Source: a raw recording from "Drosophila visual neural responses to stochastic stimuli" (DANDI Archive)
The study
The authors altered ion channel expression in single cell types of the fly motion-detection circuit, to ask how the timing of excitatory and inhibitory inputs relates to the speed tuning of motion detection. T4 (light edges) and T5 (dark edges) are direction-selective; the amacrine cell CT1 inhibits T4.

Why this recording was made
It is one of many, from flies with manipulated cell types and genetic controls. This is a living female with RNAi against the calcium channel cacophony in CT1. T4 and T5 express GCaMP6f, brighter when calcium rises, imaged by two-photon (930 nm) in the optic lobe. Left: fluorescence at fixed contrast. Right: change from each pixel's 25th percentile in this clip (dF/F, black -34.7%, white +464.7%, dim pixels damped). It covers 0 to 59.69 s, raw frames 1-780 of 12762, four averaged per frame (about 0.31 s), so faster events are blurred. Times assume 13 Hz; the series header says 3 Hz, taken to be an error. Scale is not recorded. The session included sine-wave gratings, but what was shown during this clip is not stored. Stored frames appear motion-corrected, which can leave black margins and jumps; stripes or uniform flicker are probably stray stimulus light. The clip was not chosen for its content and may be uneventful.

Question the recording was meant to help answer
How do T4 and T5 respond to visual motion when this channel is targeted in CT1?

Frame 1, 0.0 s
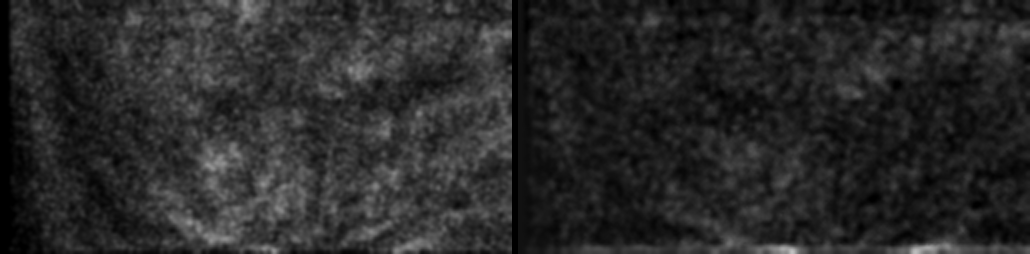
T4 and T5 cells are the first strongly direction-selective neurons in the fly's ON and OFF motion pathways. Earlier work shows that T4 dendrites in the medulla compare excitation, mainly from Mi1 and Tm3, with spatially offset inhibition from Mi4, C3 and CT1. T5 does a similar job for dark edges in the lobula, and both send axons to four direction-specific layers of the lobula plate. CT1 is a single huge amacrine cell whose terminals act largely as independent local units, one per visual column; it also contacts T5 on the null side of its dendrite (PMC7069908). Cacophony is the pore-forming subunit of the presynaptic calcium channel that triggers transmitter release, so knocking it down should weaken or reshape CT1's inhibition, perhaps in both pathways, and could shift speed tuning. The knockdown's strength cannot be judged here.

At the start, the T4/T5 population is quiet but not at its lowest level, since dF/F is slightly raised across much of the neuropil. GCaMP6f gives a dim, grainy glow with a few brighter patches and faint oblique bands, probably bundled processes or neuropil layers, though the layers cannot yet be assigned. Those patches hardly stand out in dF/F, so they mostly reflect denser or more strongly labelled processes rather than active ones. The strong dF/F along the lower border is a motion-correction edge effect. No coordinated visual response is evident yet.

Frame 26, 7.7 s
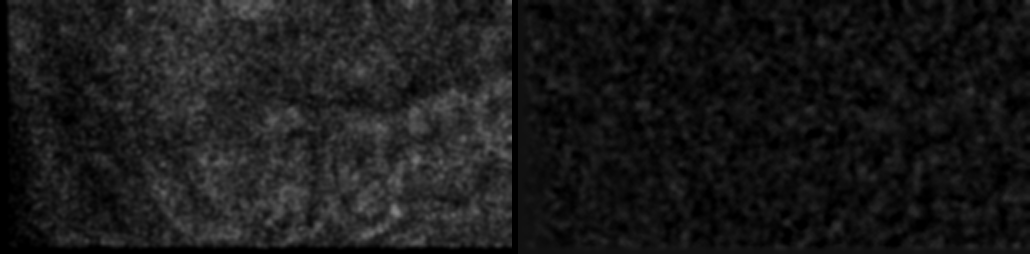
The T4/T5 population shows no coordinated calcium response here; its fluorescence sinks by about a quarter and settles. The drop is steepest in the first second or two and then slow, with the neuropil nearly flat and dark by 7.7 s. Bright regions lose proportionally more than dim ones, so the indicator signal itself is falling, as it would if calcium were clearing after earlier excitation, perhaps from the scan laser or display switching on. Changing stray light would instead lower every region by a similar amount. GCaMP6f usually decays within about a second, so the slow tail needs some lasting excitation, bleaching or another slow process.

The tissue hardly slides: the dark gap between the two neuropils stays in place to within 1% of the imaged width, and the texture remains recognisable throughout. A bright patch in the lower neuropil does fade, partly return at 3.7 s and fade again, so small depth shifts may carry individual processes in and out of focus. The border signal disappears as the black margin widens, supporting an edge effect. Nothing yet bears on CT1's inhibition of T4.

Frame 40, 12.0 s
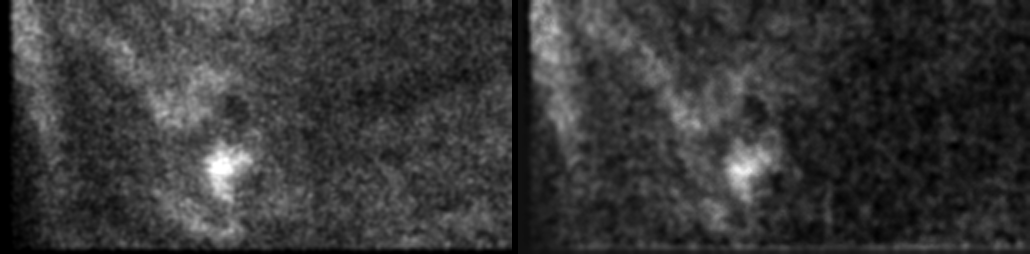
The T4/T5 population leaves its quiet state, most likely because a visual stimulus is beginning. The general background climbs from about 9 s, probably in part stray light from a brightening display, and single processes light up in succession: a short lower streak by 8.9 s, a hooked process at 9.2 to 9.8 s and a separate oblique process from 9.5 s.

A stronger response follows and travels. It appears at 11.4 s as a patch at the upper edge of the imaged neuropil, fills an oblique strip of processes by 11.7 s and reaches a compact group deeper in the neuropil by 12.0 s, while a band beside the neuropil also brightens. T4 and T5 keep the columnar order of the eye, so an edge moving across the visual field would excite neighbouring columns one after another in this way. Other flies from the same experiment, including three genetic controls, begin to brighten at 8 to 10 s and start a comparable sweep near 12 s. Independent brain movements would not be timed alike, so a shared stimulus is the best explanation. The neuropil's dark margin stays within about 1% of the imaged width, and tissue sliding sideways cannot carry the signal this far. Because controls respond too, the sweep alone does not reveal a loss of CT1 inhibition.

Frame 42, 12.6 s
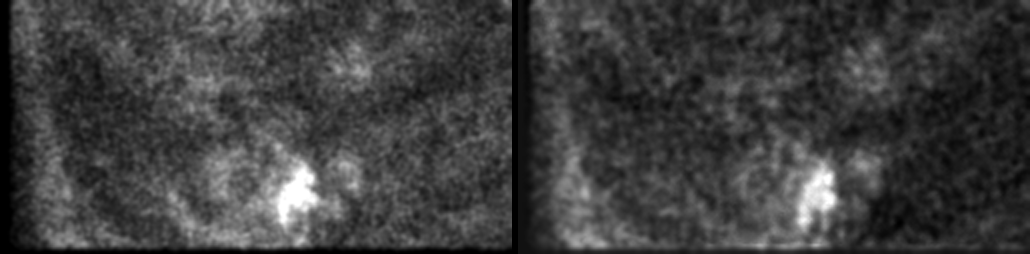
The T4/T5 response keeps travelling through the neuropil as a front of calcium. The compact patch of 12.0 s gives way by 12.3 s to a mesh of bright processes around dark gaps, and by 12.6 s the brightest signal lies at the mesh's far edge while its original site has dimmed. A moving edge would produce this sequence by exciting adjacent retinotopic columns in turn.

A second structure follows at the same moment. The band beside the neuropil lights first at its upper end, at 12.0 s, and its lower end has joined by 12.3 s, as expected if a second retinotopic layer is being crossed by the same stimulus. A sharp fibre bundle between the two brightens at 12.3 s and is mostly gone about 0.3 s later; it could be axons linking a dendritic layer with its terminals, perhaps T4 dendrites in the medulla with lobula plate layers, though the anatomy is not labelled. Such a quick loss does not need movement: responses in control flies from this series also lose half their size in about 0.3 to 0.5 s. The tissue shifts by only about 1% of the imaged width here, and depth changes may still alter brightness. The dark gaps could be unlabelled profiles or cell bodies with dim nuclei.

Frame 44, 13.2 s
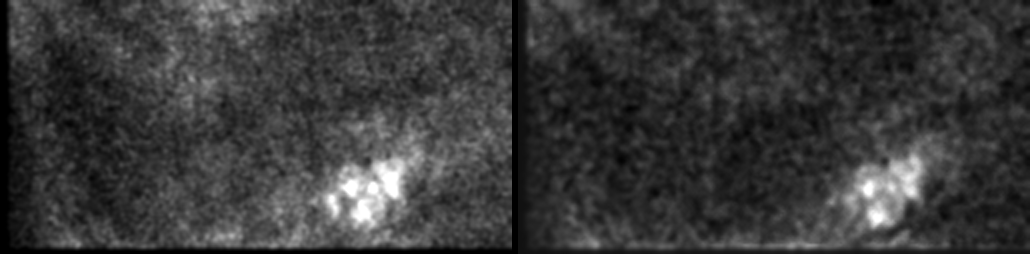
The calcium front continues through neighbouring groups of T4/T5 processes in the same direction as before. A dim patch beside the previous hot spot becomes the brightest site by 12.9 s, the former site leaves only a faint mesh, and by 13.2 s the active group has broken into a cluster of puncta a little farther along. At least one small spot just ahead of the peak at 12.9 s seems to stay in place at 13.2 s while its neighbours brighten or dim, as expected if calcium rises and falls in fixed terminals or dendrites.

The band beside the neuropil fades by 12.9 s, so it seems to have been crossed already. A single packet on an otherwise even background fits one moving edge better than a repeating grating, which should drive several regions at once. The neuropil's margin is still in place to within about 1% of the imaged width, so the travelling patch is not the tissue sliding sideways, although small depth changes could contribute to the changing puncta. CT1's role remains untested.

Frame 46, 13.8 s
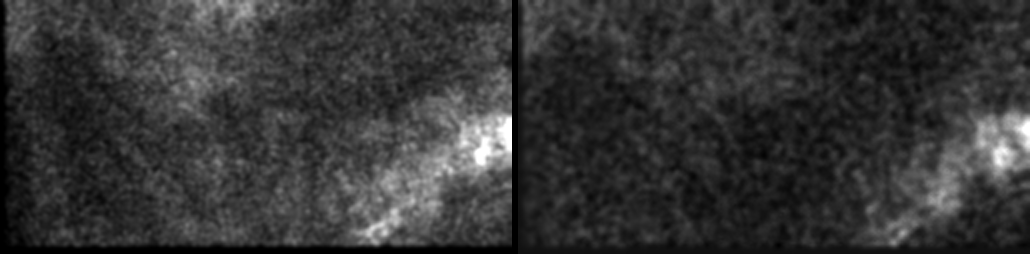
The T4/T5 response runs out along one oblique strip, probably a direction-tuned layer of the lobula plate, and completes its crossing. The compact cluster of 13.2 s stretches into a sharply bordered band by 13.5 s, and by 13.8 s the brightest processes lie at its far end, reaching the edge of the imaged area, while the middle keeps a dim, diffuse glow. The front has therefore taken about 2.4 s to pass from the neuropil's upper edge, where it began at 11.4 s, to the end of the strip. An edge exciting successive retinotopic columns would do this, with the trail reflecting calcium clearance and GCaMP6f decay.

A short streak at the strip's near end stays lit behind the front and fades through 13.8 s, so some processes lag their neighbours. Individual puncta do not keep their pattern, and most lose their sharpness within about 0.6 s; rapid rise and fall in different terminals could explain that, with small depth shifts added. A distant patch of neuropil and the dark margin hold their place. Other flies, controls among them, show a comparable sweep at this time, so a visual response is much more likely than movement of this brain.

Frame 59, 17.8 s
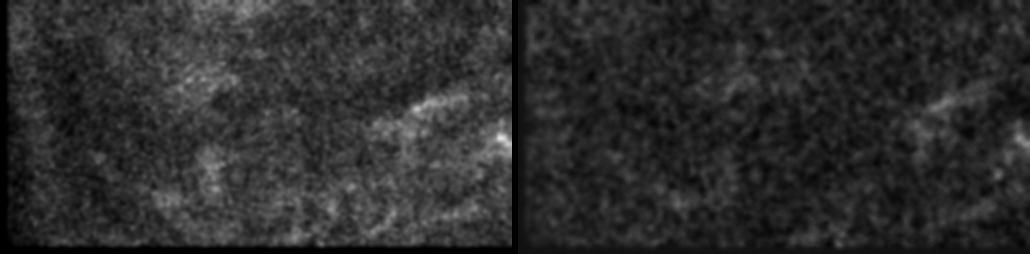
The T4/T5 strip loses most of its signal within about 0.6 s of the front passing, an ordinary fall for calcium and GCaMP6f after a brief excitation. Only a small group of processes at the edge of the imaged area stays bright, holding near 300% dF/F until 16.6 s and weakening by 17.8 s without changing place. Several seconds is too long for leftover indicator signal, so those cells are probably still receiving excitation, unless a depth shift has brought dense processes into focus.

The general background does not return to its early level: it stays roughly 40% higher, mostly as a nearly even addition over bright and dim neuropil alike. That is what stray light from a display still brighter than before would add, and it suggests that the front of 11.4 to 13.8 s was a bright edge which left the screen lit. T4, the ON pathway, would then be its main responder. Finer structure also shows from 16.0 s: a curved process at the strip's lower end, an oblique process beside the former strip by 17.2 s, and a patch farther across the neuropil from 16.6 s. Their dF/F is modest, so weak calcium and small depth shifts cannot be separated. Nothing here isolates CT1's contribution.

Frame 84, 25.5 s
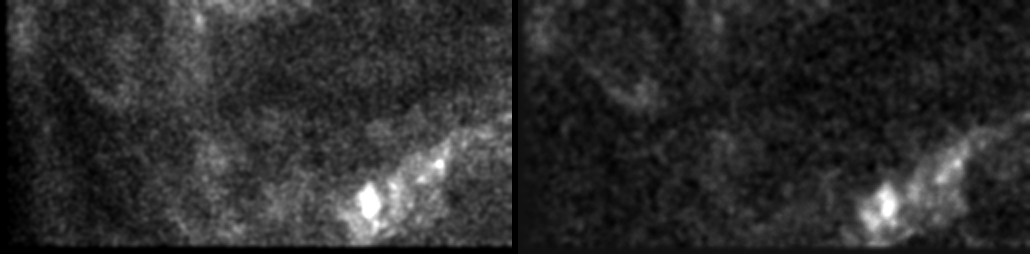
The T4/T5 population falls quiet and then produces a second travelling response along the route of the first. The edge processes fade by about 18.5 s and a small upper patch fades after 20 s, leaving only the raised background, which begins to ease from about 21 s, and a short curved process at the edge of the imaged area from 21.8 s. An oblique process on the neuropil's opposite side lights at 23.7 s, a compact group beside it at 24.3 s, and the bright site then moves on through the lower neuropil with each frame until, by 25.5 s, it forms an oblique strip with a hot spot and beaded puncta like clustered terminals or dendrites.

The order and the band match those of 12.0 to 13.5 s, about 12 s earlier, as expected if a second edge moved in the same direction over the same columns. The background is now easing instead of rising, so this edge is probably dark, and T5, the OFF pathway, would carry the response. Other flies, including controls, also respond at 24 to 25 s. A curved process and some background texture change too, so small depth shifts may be superimposed. The sweep in controls means it cannot be credited to altered CT1 inhibition.

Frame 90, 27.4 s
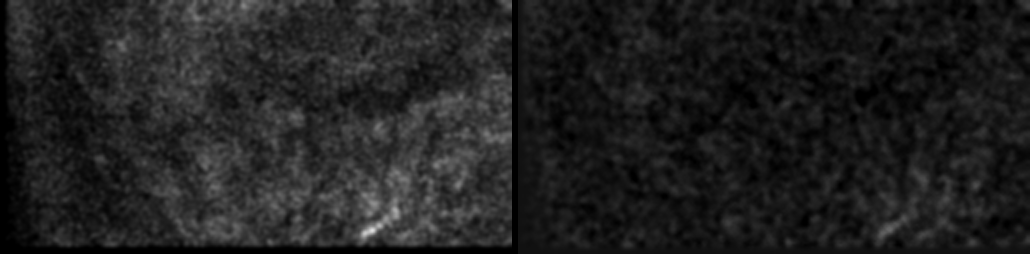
The T4/T5 strip completes its second sweep much as it did the first: the brightest signal passes from the lower hot spot to the strip's far end by 25.8 s, lingers there weakly at 26.2 s and is almost gone by 26.5 s. One punctum midway along stays in place while it brightens and dims, as expected if calcium rises in fixed processes in turn. The hot spot loses most of its signal in about 0.3 s, which is within the range seen in control flies of this series, so the decay is neither proof of movement nor a sign of weaker CT1 inhibition.

The band beside the neuropil, which reached about 180% dF/F during the first sweep, stayed below 60% in this one. If that band holds T4 dendrites, its silence fits a dark edge that drives T5 instead, and the background falling through these seconds fits a darkening display. Both readings are inferences, since the stimulus is not recorded.

Afterwards a distant curved process and a short lower streak are both sharp at 26.8 s and weaker at 27.1 s, and only the streak recovers at 27.4 s; small depth shifts may explain these faint changes.

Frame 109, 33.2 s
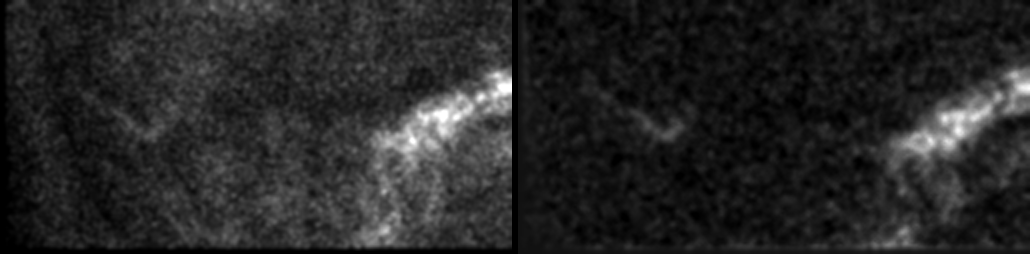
The T4/T5 population rests for about four seconds and then responds again, now starting from the opposite end. The lower streak fades by 29.2 s, and both dF/F and the general background sit at their lowest through 32.3 s. By 32.9 s the strip's far end, the last part reached by the earlier sweeps, lights first; by 33.2 s beaded processes shine farther down the strip and finer ones run from it toward the former streak.

The active strip also lies elsewhere. It follows the upper margin of the neuropil, about a fifth of the imaged height above the band used at 13.5 and 25.5 s, while the neuropil itself has moved by no more than about 1% of the imaged width. Front-to-back and back-to-front motion drive T4 and T5 terminals in two adjacent lobula plate layers (PMC5582866), so an edge moving the opposite way would reverse the order and switch the layer, as seen. Control flies make the same switch at this time.

A distant V-shaped process appears in nearly the same place as the hook of 9.2 s, perhaps because the same cells respond at the start of each bright stimulus. CT1's effect remains untested.

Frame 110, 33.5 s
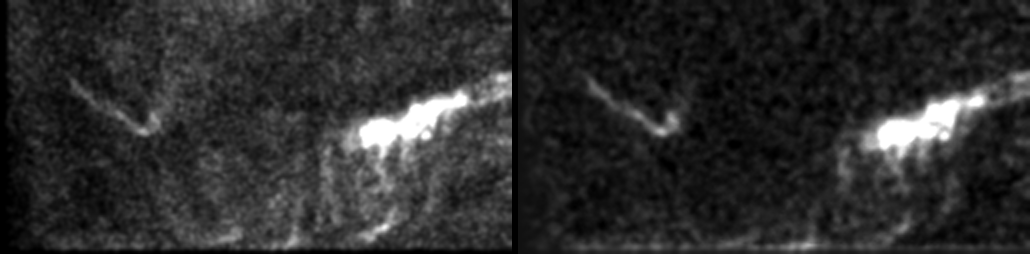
The T4/T5 front moves down the strip, and the separate beads of 33.2 s merge into a mass at or above the display limit in its lower and middle parts within about 0.3 s. GCaMP6f can rise that fast, so strong calcium entry into a local group of terminals is likely. Fine neurites extending from the strip into the neuropil also show, perhaps branches of the same cells carrying the response.

The strip's far end dims as the lower part peaks, so the response is a travelling front running opposite to the two earlier sweeps, as an edge crossing the visual field the other way would produce. The general background starts to rise again at about this time, as it did from 9 s, which suggests a bright edge. The distant V-shaped process sharpens in place, so it is probably active too. The neuropil's margin shifts by only about 1% of the imaged width, and although depth may change slightly, that cannot move the peak along the layer in this order. The clipped signal and lack of a matched control response mean its size cannot be credited to weakened CT1 inhibition.

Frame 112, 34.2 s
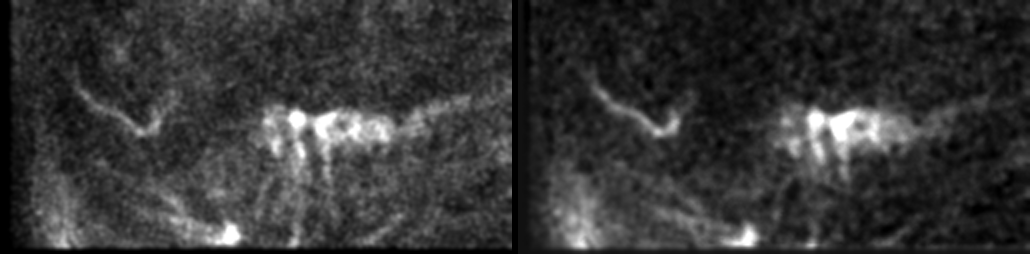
The T4/T5 front keeps advancing toward the strip's lower end. The saturated mass of 33.5 s retreats from the upper part by 33.8 s, and by 34.2 s it has broken into puncta and a ring around a dark gap, reaching past the strip's former end. Parallel neurites hang below the puncta at fairly regular intervals, perhaps one per visual column, so calcium rising in neighbouring columns in turn explains the advance well.

The V-shaped process hardly moves while its second arm emerges, so the tissue is not sliding. A patch with fanning fibres and a diffuse glow strengthen in the lower neuropil, and the band beside it begins to brighten from its lower end. At 12.0 s that band lit from its upper end, so the second structure also seems to be crossed in reverse. Two structures reversing together are easier to explain by a stimulus moving the other way over two retinotopic layers than by a tilting sheet of tissue. The signals along the lower border here are real processes more than margin effects. Altered CT1 inhibition cannot be inferred.

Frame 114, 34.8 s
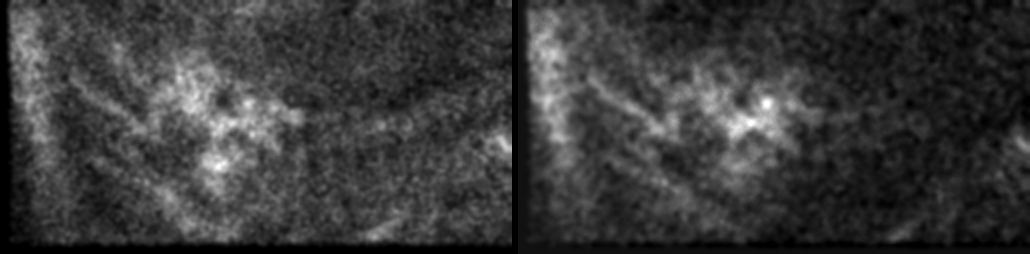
The calcium front leaves the strip and spreads into the processes beyond it, continuing the reversed sweep. The puncta and hanging neurites of 34.2 s give way by 34.5 s to a compact wedge with one hot spot and a short branch, then by 34.8 s to a dimmer, wider mesh around dark gaps, in the region where the sweep of 12.0 to 12.3 s passed early on. New shapes are expected as different cells become active, and decay within about 0.3 s is within the range of responses in control flies, so these changes do not require tissue moving through focus.

The band beside the neuropil confirms the reversal: its lower part peaks at 34.5 s and its middle at 34.8 s, with the upper end still rising, whereas it lit from the top at 12.0 s. It was silent during the sweep at 24 s, so it responds to alternate sweeps. With the background rising again, a bright edge and the T4 pathway are the likely cause, perhaps with T4 dendrites in that band, though polarity is inferred. An oblique fibre bundle between band and neuropil brightens at 34.5 s and fades, as it did at 12.3 s. CT1's effect remains untested.

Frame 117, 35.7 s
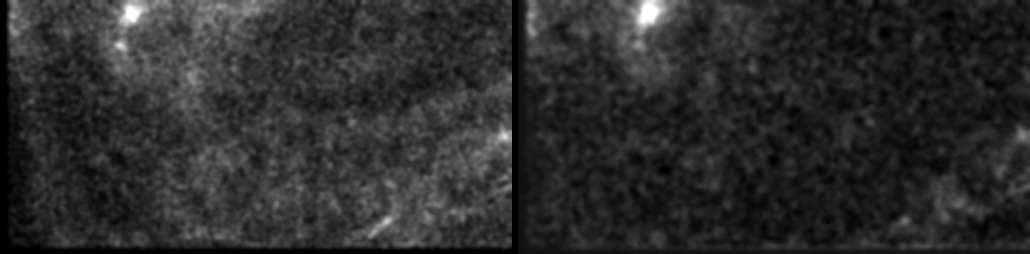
The T4/T5 front finishes its reversed crossing where the first sweep began. The mesh loses its hot spots by 35.1 s and is nearly gone by 35.4 s, while the upper neuropil and the upper end of the band beside it peak at 35.1 s. At 35.4 s a compact spot appears at the upper edge of the imaged neuropil, at almost exactly the site that was brightest at 11.4 s, and it nears the display limit by 35.7 s with a smaller punctum below. The whole passage has taken about 2.5 s, close to the 2.4 s of the first sweep, so both fronts probably crossed the same retinotopic map at similar speeds in opposite directions.

The V-shaped process fades as the front leaves. A dark gap in the mesh and the neuropil's margin stay roughly in place, so the tissue is not sliding. The view does not return to that of the quiet period, because the background remains clearly raised, as after the first sweep, probably from a display left bright. Controls show a reversed sweep at the same time, so the passage itself does not reveal CT1's contribution.

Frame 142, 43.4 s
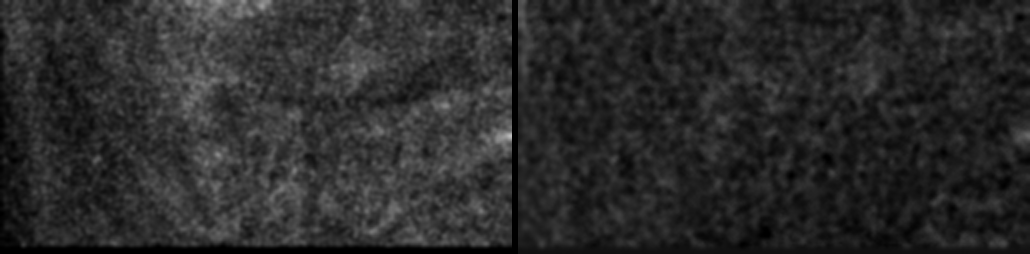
The T4/T5 population makes no further sweep, and the group of processes left bright at 35.7 s fades over about three seconds. Its main spot still exceeds 300% dF/F at 37.5 s, falls to half its peak by 37.8 s and is gone by 38.8 s. It stays in place as it dims, so it is not slipping out of view. Such a plateau outlasts GCaMP6f decay, and it suggests continued excitation in a few processes at the end of the sweep's path, although a depth change cannot be excluded.

Other signals are brief and local: a fibre in the lower neuropil is bright from 38.5 to 39.1 s, and a patch in the upper neuropil flares at 41.5 s together with the upper end of the band beside it. The black margin widens in that frame, so movement may explain the flare. The neuropil is not truly back at rest, because the background stays about as high as at 15 to 20 s, mostly as an even addition that fits stray light from a display left bright. T4 and T5 respond to change and motion, so a steady bright screen with little calcium is what one would expect. This stretch gives no measure of CT1's inhibition.

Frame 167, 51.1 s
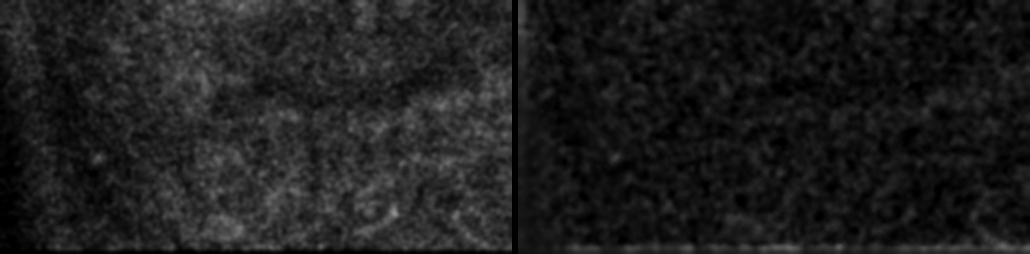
The T4/T5 strip produces a fourth sweep, again starting from its far end. That end lights at 45.2 s, beaded processes brighten along the upper margin of the lower neuropil by 45.8 s with branches descending at the lower end, and the front leaves the strip as a compact wedge at 46.8 s. Two patches higher in the neuropil follow at 47.1 s and a spot at its upper edge at 47.7 s, so the response takes the same order as the sweep of 32.9 to 35.4 s, in the same layer.

The sweep comes about 12 s after the third, just as the second followed the first, and it repeats its predecessor's direction. The band beside the neuropil stays nearly silent again, below 60% dF/F, and the background falls from about 47 s to the quiet level by 51 s. A dark edge moving in the reversed direction, and so T5, is therefore the likely driver. A diffuse signal inside the neuropil's opposite margin at 47.1 to 47.7 s may be part of the OFF pathway, though it cannot be identified. Other flies, controls included, sweep at 45 to 47 s, so independent brain movement cannot set this schedule. By 51.1 s the population is quiet apart from a faint lower fibre. CT1's effect remains untested.

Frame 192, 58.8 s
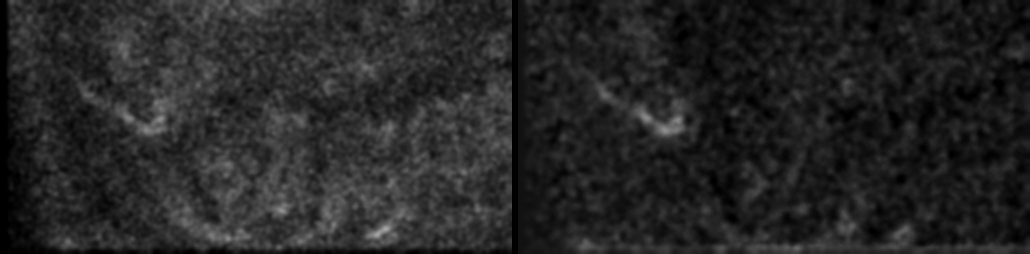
The T4/T5 population rests for about five more seconds, then a hooked process far from the strip lights up as a new stimulus probably begins. The lower fibre fades by 52.3 s and dF/F stays flat through 56.9 s, with the background at its lowest. The hook is faint at 57.2 s, distinct at 57.5 s while most surrounding texture still looks like the quiet view, and remains clear at 58.8 s. It has the same shape and nearly the same place as the processes of 9.2 to 9.8 s and 33.2 to 34.8 s, so the same cells are probably active each time.

Those three appearances are about 24 s apart, and each coincides with the start of a rise in background. A bright stimulus entering the display would explain both, which makes these processes probable members of the ON pathway. Fine fibres, a curved outline and a short lower streak also emerge by 58.8 s; a lower streak came on with the hook at 9 s too, so they need not be a focal shift, though the margin does change slightly. No sweep runs through the strip yet. CT1's effect remains untested.

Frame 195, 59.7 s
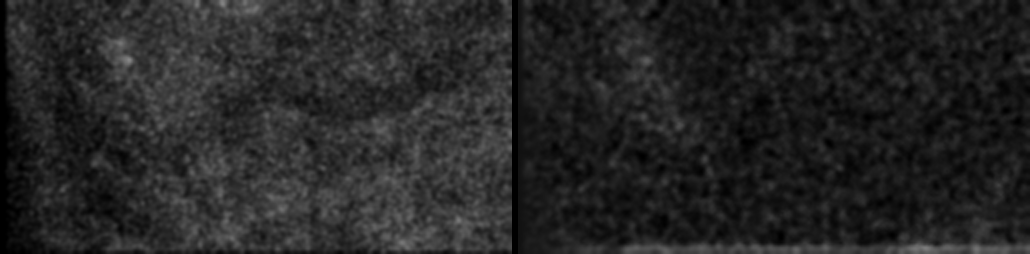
The T4/T5 population ends the clip partway through what is probably a new response, not at rest. The hooked process stays clear to 59.1 s, its long arm more evenly lit and its short arm still visible, then by 59.4 s shrinks to a faint smudge near the bend. Calcium clearance can account for that loss, since signals in these flies often halve within about 0.3 s, and a small depth change may add to it: the lower streak dwindles to a punctum and vanishes, the curved outline fades, and the lower border signal surges as the correction shifts the frame.

The background remains well above the level of 52 to 56 s, so the display, if it is the source, is still brighter. No strip activity has joined the hook. That is not informative, because in the first sweep the strip itself responded only about three seconds after the background began to rise, and a stimulus moving in another direction might use a layer outside this plane. The minute ends with four ordered sweeps through fixed tissue. Sweeps with the same timing occur in control flies, so T4 and T5 still respond to this stimulus when cacophony is targeted in CT1, but no change in speed tuning can be read from it.

